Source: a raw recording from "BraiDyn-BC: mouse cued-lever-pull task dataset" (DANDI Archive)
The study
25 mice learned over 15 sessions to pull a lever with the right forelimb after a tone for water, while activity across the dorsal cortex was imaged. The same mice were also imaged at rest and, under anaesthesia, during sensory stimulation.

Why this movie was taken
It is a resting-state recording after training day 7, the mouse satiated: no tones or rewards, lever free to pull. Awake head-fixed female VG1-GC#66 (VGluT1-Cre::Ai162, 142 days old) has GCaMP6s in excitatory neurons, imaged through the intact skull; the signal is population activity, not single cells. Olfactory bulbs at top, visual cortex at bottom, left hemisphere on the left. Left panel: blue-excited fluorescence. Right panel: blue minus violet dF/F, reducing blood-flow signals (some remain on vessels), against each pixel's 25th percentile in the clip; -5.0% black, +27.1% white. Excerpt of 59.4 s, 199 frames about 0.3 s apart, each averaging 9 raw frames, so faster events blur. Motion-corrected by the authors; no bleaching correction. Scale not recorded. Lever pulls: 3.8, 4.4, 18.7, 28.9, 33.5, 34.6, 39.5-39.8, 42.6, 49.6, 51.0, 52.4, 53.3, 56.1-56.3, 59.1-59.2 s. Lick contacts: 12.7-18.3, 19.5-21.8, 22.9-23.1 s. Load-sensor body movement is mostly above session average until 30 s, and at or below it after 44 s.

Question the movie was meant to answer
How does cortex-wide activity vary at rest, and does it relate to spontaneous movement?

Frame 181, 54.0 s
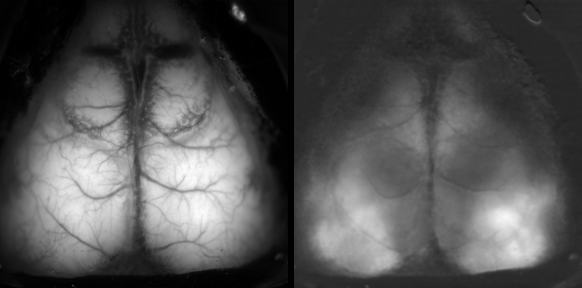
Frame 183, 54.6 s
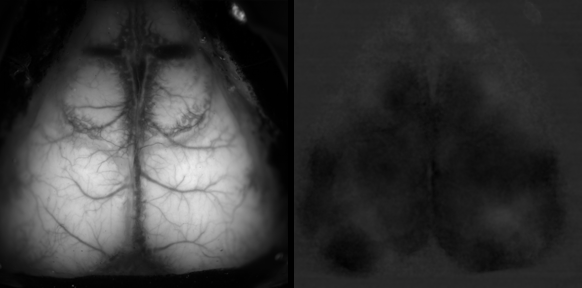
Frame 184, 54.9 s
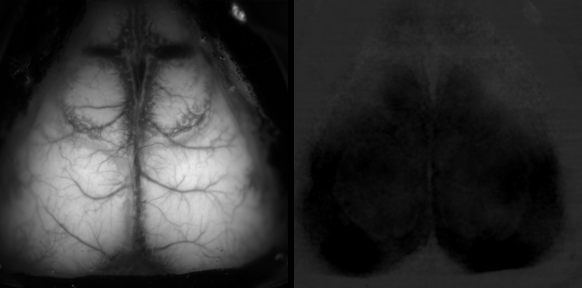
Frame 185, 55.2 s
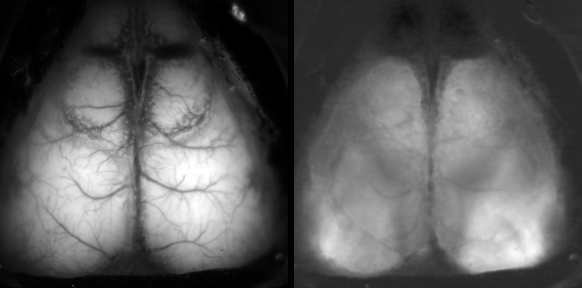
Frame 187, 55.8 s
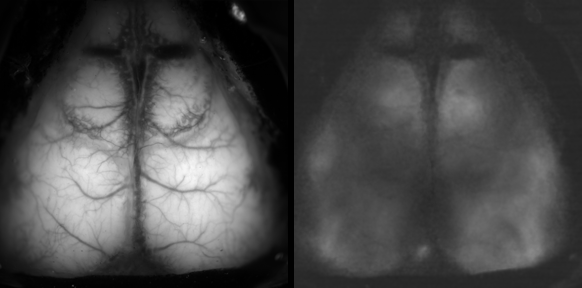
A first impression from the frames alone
Clustered visual-midline bursts alternate with deep shared troughs while movement is low. Seen: bursts at 54.0, 55.2-55.5 and 58.2 s are separated by troughs at 54.9 and 57.3-57.6 s that reach the display floor, and the second burst rises from near that floor within one frame. Load-sensor movement is at or below average after 44 s. Established: quiet waking can show large synchronized cortical fluctuations. Inference: the mouse may have entered a lower-arousal state in which silence is followed by rebound recruitment led by visual cortex. Eye movements or abnormal synchrony remain possible, and the strong 39.3 s visual event occurred outside this cluster, next to a pull.

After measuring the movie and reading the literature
Brief visual-cortex bursts favour low-movement periods
In six one-minute clips from four mice, 26 of 31 brief bursts in visual cortex, most also involving midline strips, fell in low-movement periods, but the depth of the dip beforehand did not predict the size of the next burst.

Three tests the first reader's explanation needs could not be run: eye and pupil alignment, local field potentials, and whole-session counts. A fourth, that deeper troughs predict larger bursts, was run and failed in all six clips. The observation stands; the proposed mechanism does not.

Seen: visual cortex peaks at 54.0, 55.2-55.5 and 58.2 s, with dips at 54.9 and 57.3-57.6 s. The second burst rises 23 points in one 0.3 s frame, and the uncorrected blue image shows it too. The image did not move and the olfactory bulbs did not brighten. Retrosplenial strips join all three bursts; medial frontal cortex joins strongly only in the second. The dips are the clip's deepest, but another reaches the display floor at 44.1 s, and blood flow may deepen the one near 57 s.

Repeats: with thresholds fixed after seeing this clip, I counted 31 brief visual events in six clips from four mice. Retrosplenial cortex rises in 27 and medial frontal cortex in 21. Twenty-six fall in below-average-movement bins, against 16.3 expected. The pooled bias survives nine threshold choices and removal of the main clip. It is not uniform: only two of six clips pass alone, the main clip does not (p = 0.22), and one clip's single event fell in high movement.

Not supported: after the lowest frames, activity was below average in six of six clips. Within low movement, two clips, including this one, go the other way, and these differences were not tested. Visual leadership is also unproven, since frontal cortex peaks in the same frame in 16 of 21 events. Nor are these clearly a separate event type, since broad movement-linked events in the main clip have similar maps.

The best reading is a known kind of state: quiet-waking cortex fluctuates strongly. The nearest paper I opened, PMC10592480, reports such fluctuations at rest with lower arousal, mainly in anterolateral frontal cortex; what remains here is their brief visual-midline form. Eye movements are the main open rival. Pull timing is not above chance in any of six clips, although the three bursts themselves lie within 0.9 s of pulls. Epileptiform flashes are unlikely: the published ones are anterolateral, and the authors report none.

Averaging nine raw frames cannot create these bursts, but it blurs width and order. The per-clip baseline means a dip is low activity, not proven silence, and one minute cannot show that the late grouping is more than chance. Aligning the 30 Hz whole sessions with the eye video would decide.

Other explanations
1. Saccade, blink or whisk as the trigger: about 15%, untested. For: centred on visual areas; at 58.2 s lateral visual cortex exceeds the V1 core (17.3 v 11.2%). Against: whole-cortex participation at 55.2 s. Darkness makes external light changes unlikely but not eye movements.
2. Lever-pull related: about 5% as the general cause. For: the three bursts are within 0.9 s of pulls; in rec_16131020 two bursts coincide with pulls (21.0/20.9 s, 31.8/31.8 s), and their maps resemble the pull-adjacent 39.3 s event (r 0.75-0.89). Against: no proximity beyond chance in 6 of 6 clips (p = 0.12, 0.22, 0.86, 0.90, 0.83, 0.92).
3. Epileptiform GCaMP-line flashes: about 3%. For: brief, large, bilateral, Slc17a7-Cre with a tTA/TIGRE line. Against: published ones are largest anterolaterally and typically absent in visual cortex; source authors report none in their animals; no obvious separate prominence group here. 0.3 s averaging weakens this test.
4. Rebound after silence: about 5%, see above.
5. Motion, illumination or processing artefact: <2%. Residual blood flow could shape the later trough but not a one-frame 23-point rise.

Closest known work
Nearest: PMC10592480 (opened, passages), awake cortex-wide imaging. Same: strong fluctuations at quiet rest, larger at lower arousal, not tied to discernible movement. Differs: emphasis on anterolateral frontal cortex. What is left as new here is only the visual-midline form of the brief bursts.
PMC7758730 (opened, passages): widefield global synchrony is higher when disengaged; 3-6 Hz in a task, too fast for this movie.
PMC6510533 (opened, passages): bilateral ongoing activity without body or eye movement, strongest near the midline; no burst-trough sequence.
PMC5604087 (opened, passages): brief bilateral GCaMP-line flashes, but anterolateral.
PMC9876570 (opened, passages): awake ripple-linked cortical deactivation, strongest in retrosplenial cortex; possible cause of dips, untested.
PMC6476345 (abstract only): synchronised states with large low-frequency activity can occur in quiet waking.

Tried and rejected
Rebound by trough depth (0 of 6 clips) and by look-ahead after low frames (below average in 6 of 6; low-movement version mixed, 2 of 6 higher). In the main clip, all movement levels, deeper global pre-troughs went with smaller, not larger, peaks (rho 0.53, p = 0.049). Pull locking: 0 of 6 clips. Visual variability against movement: none here (rho 0.15, p = 0.44), nor in rec_16131020 (0.03); negative in rec_16131001 (-0.46, p = 0.01). Map uniqueness of brief events: not in the main clip. Averaging and excerpting: 0.3 s averaging cannot create the bursts, but makes widths and lead times unreliable; the per-clip baseline sets where 'trough' begins; a 59.4 s excerpt of 10 min cannot show that the late cluster is more than chance grouping. Two literature searches were refused, so the search was short.

